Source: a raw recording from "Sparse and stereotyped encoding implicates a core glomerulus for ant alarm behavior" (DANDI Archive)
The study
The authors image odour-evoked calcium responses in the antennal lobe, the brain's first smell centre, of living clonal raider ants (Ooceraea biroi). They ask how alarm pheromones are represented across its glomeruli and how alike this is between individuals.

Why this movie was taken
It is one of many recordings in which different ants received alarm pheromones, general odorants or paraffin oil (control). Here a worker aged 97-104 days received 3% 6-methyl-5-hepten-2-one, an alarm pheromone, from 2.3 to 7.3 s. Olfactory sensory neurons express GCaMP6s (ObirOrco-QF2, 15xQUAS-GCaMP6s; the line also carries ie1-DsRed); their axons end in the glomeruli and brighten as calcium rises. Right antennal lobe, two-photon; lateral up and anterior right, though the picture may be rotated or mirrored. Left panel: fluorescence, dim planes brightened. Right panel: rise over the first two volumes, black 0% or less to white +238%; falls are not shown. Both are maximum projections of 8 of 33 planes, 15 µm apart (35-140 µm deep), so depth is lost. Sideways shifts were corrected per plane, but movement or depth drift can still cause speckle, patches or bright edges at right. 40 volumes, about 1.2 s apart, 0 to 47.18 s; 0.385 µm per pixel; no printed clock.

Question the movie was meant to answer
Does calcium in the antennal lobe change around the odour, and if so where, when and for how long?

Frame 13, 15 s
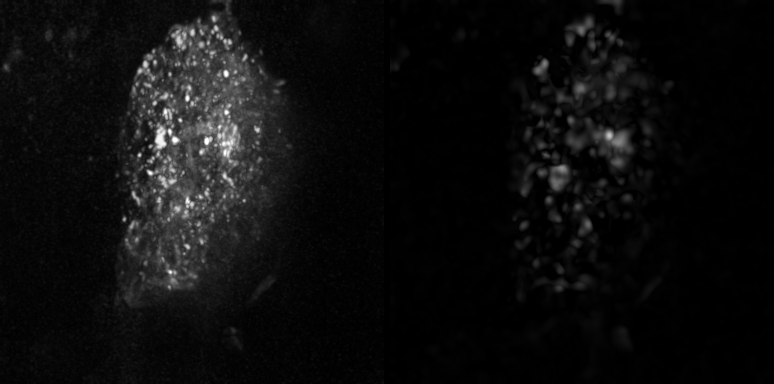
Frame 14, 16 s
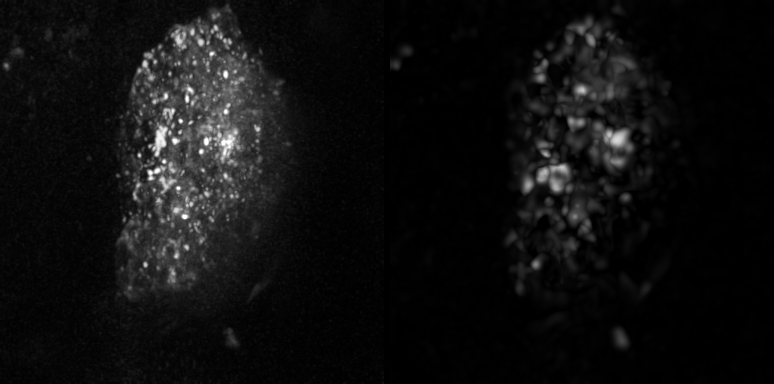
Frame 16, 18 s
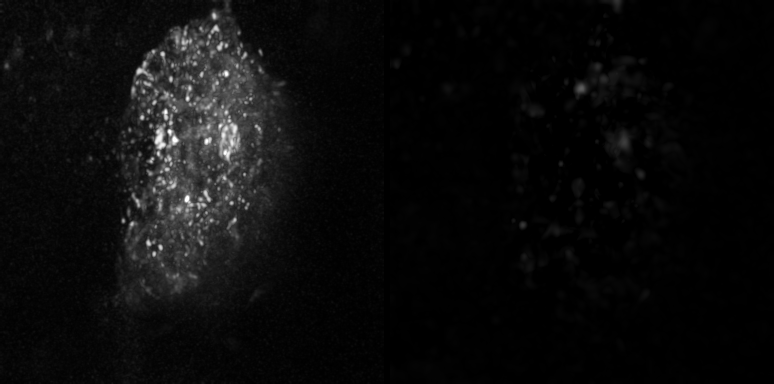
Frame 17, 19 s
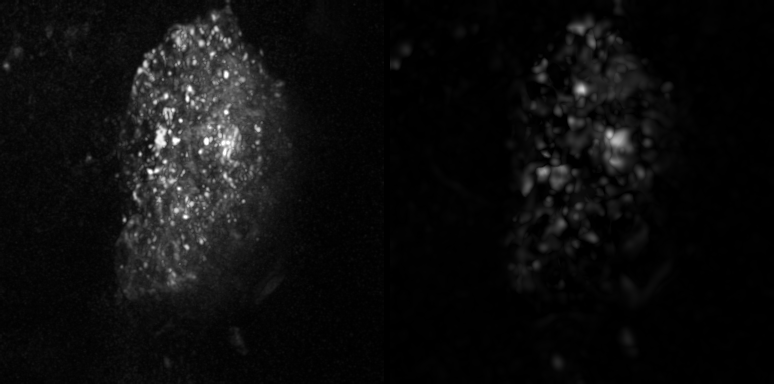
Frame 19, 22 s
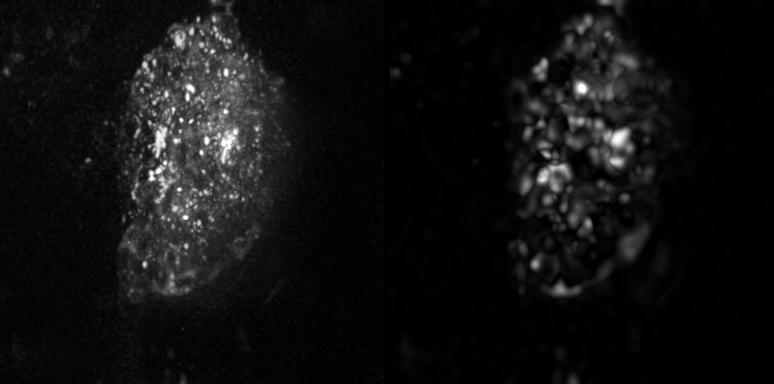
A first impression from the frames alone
A small near-end site follows one smooth rise and fall while surrounding signals jump with movement. Frames: the spot emerges at about 13-16 s, survives the realignment at 18 s as the most distinct point in the lobe, peaks near 22 s, and declines gradually through the 30 s and 41 s disturbances to a dim spot at 47 s. Nearby patches jump between volumes. Inference: a smooth course through several movements is what a calcium transient would give. It looks smaller than the first glomerulus, so it could be a small glomerulus, part of one, or a single axonal varicosity. Its decay of over 20 s is much slower than GCaMP6s unbinding alone would explain, so input or slow calcium clearance would have to persist.

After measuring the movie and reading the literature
A small pheromone-trial spot lights late, fades slowly
In one ant's first smell centre, a spot a few micrometres wide brightened several seconds after a brief puff of alarm pheromone and was still raised at the end of the recording; a site about 2 micrometres from the matching place also brightened late in the one repeat trial examined, but no odour-free control could be checked.

Untested first: no paraffin-oil movie was on offer, single planes cannot be recovered, and only one repeat was available. Odour as cause and any mechanism for slow decay are therefore inference.

The question is whether one small spot reports calcium in odour-sensing axons or only tissue sliding under the microscope.

The tissue does slide: the spot's surround correlates only 0.34 with baseline by the end. At 18 s it happens to return to an early position. Most bright patches nearly vanish there, but the spot stays at about twice its brightness in position-matched frames. Its excess, +85 grey levels, is the largest in the lobe, next 45. Against this, early frames compared the same way reach 57 and, with a poorer match, 108 elsewhere, so size alone is not proof; at the spot's own place they reach only 12-31. Movement is an unlikely, not excluded, cause.

In the one repeat with the same ant and odour, the strongest rise-panel site at 16-23 s is about 2 µm from the predicted position, a strength matched near 0.5% of lobe positions. Three of ten leading sites match between these trials against 0.56 by chance; one of ten matches in the 4-methyl-3-heptanol trial. Both tests were made after looking. In the repeat's position-matched fluorescence the site ranks only second to eighth, and another strong site there has no counterpart here. The repeat shows an arc I read as a glomerular edge; here the spot is 2-4 µm wide.

The stated time course needs trimming. The 22 s peak is a clipped plateau; the trace falls to 44% of its neighbours at 18 s; 56-64% of the plateau remains at the end. Later frames are lower in 20 of 23 overlapping position-matched pairs, but frames 26 and 35 are nearly equal. Decline is visible, its rate is not established, and in the repeat the fall coincides with a position change.

Processing could contribute. Taking the largest rise among eight planes, against two baseline volumes, favours puncta shifting in depth, and saturation shapes the plateau. Averaging cannot explain the matched doubling in the left panel, although that is also a projection.

The delay is partly ordinary: the nearest opened paper, PMC11265976, says responses typically follow frame 5 and averages peaks over frames 9-14. Prolonged axonal responses are known in Drosophila (PMC5960692). The source paper was not readable. What may be new is one late, small site with this odour in one ant: a new case of a known kind.

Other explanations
1. Depth drift or a plane-specific shift brings a bright punctum into an imaged plane (about 20% as main cause; likely contributes to later amplitude and decline). For: surround correlation to baseline falls from 0.92 to 0.34; movement components fit 84-87%; imperfectly matched early frames produce differences up to 108 elsewhere. Against: at frame 16 even the 7-18 px surround matches frames 7 and 10 at 0.91-0.92 while the spot doubles; a site in nearly the same place in the repeat.
2. Spontaneous, air or solvent response (about 20%). For: no vehicle movie; late onset. Against: similar place and delay in two trials; with 4-methyl-3-heptanol the place reaches 50%, matched or exceeded at 27% of lobe positions, and ranks 12th-85th in position-matched fluorescence. That is one trial, itself drifting, with a broad early rise around the place.
3. A single varicosity with unusual calcium handling (about 30% for this movie's structure). For: 2-4 µm width. Against: arc-like fluorescence in the repeat (read by eye).
4. Lingering odour or slow sensor and calcium clearance explains the persistence: plausible, not separable.

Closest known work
PMC11265976 (opened): nearest; same line and method, sparse alarm-pheromone responses in few glomeruli, usually starting after frame 5. Imaging there describes 4-methyl-3-heptanone and -heptanol, not this odour; the passages I read do not single out a late, small site. PMC5960692 (opened): Drosophila receptor-neuron axons show on, off and prolonged calcium responses outlasting odour; same kind of persistence, other insect. PMC6581506 (opened): Drosophila terminal calcium sustained during long stimulation, not after a 5 s pulse. PMC8270923 (abstract only): differing presynaptic activity within single Xenopus glomeruli, relevant to the varicosity reading. PMC13733831 (abstract available only): spontaneous activity in ant pupae. PMC9941220 (searched within for the compound name, no match): alarm behaviour. Left as new: at most one late site with this odour in one ant.

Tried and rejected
Regression on movement components: indecisive, since drift and rise share a time course. Decay fitting: 31-61 s, so no rate is claimed. Lower doublet near (155,265) as the intended site: rejected, since it is near floor until frames 19-20. Other ants: rec_15992991 has late-rising points (for example (198,168), 8% to 199%) and rec_16002660 weaker ones (2% to 32%), but no landmark match is defensible and depth drift was not excluded. Single-plane traces are impossible from projections.

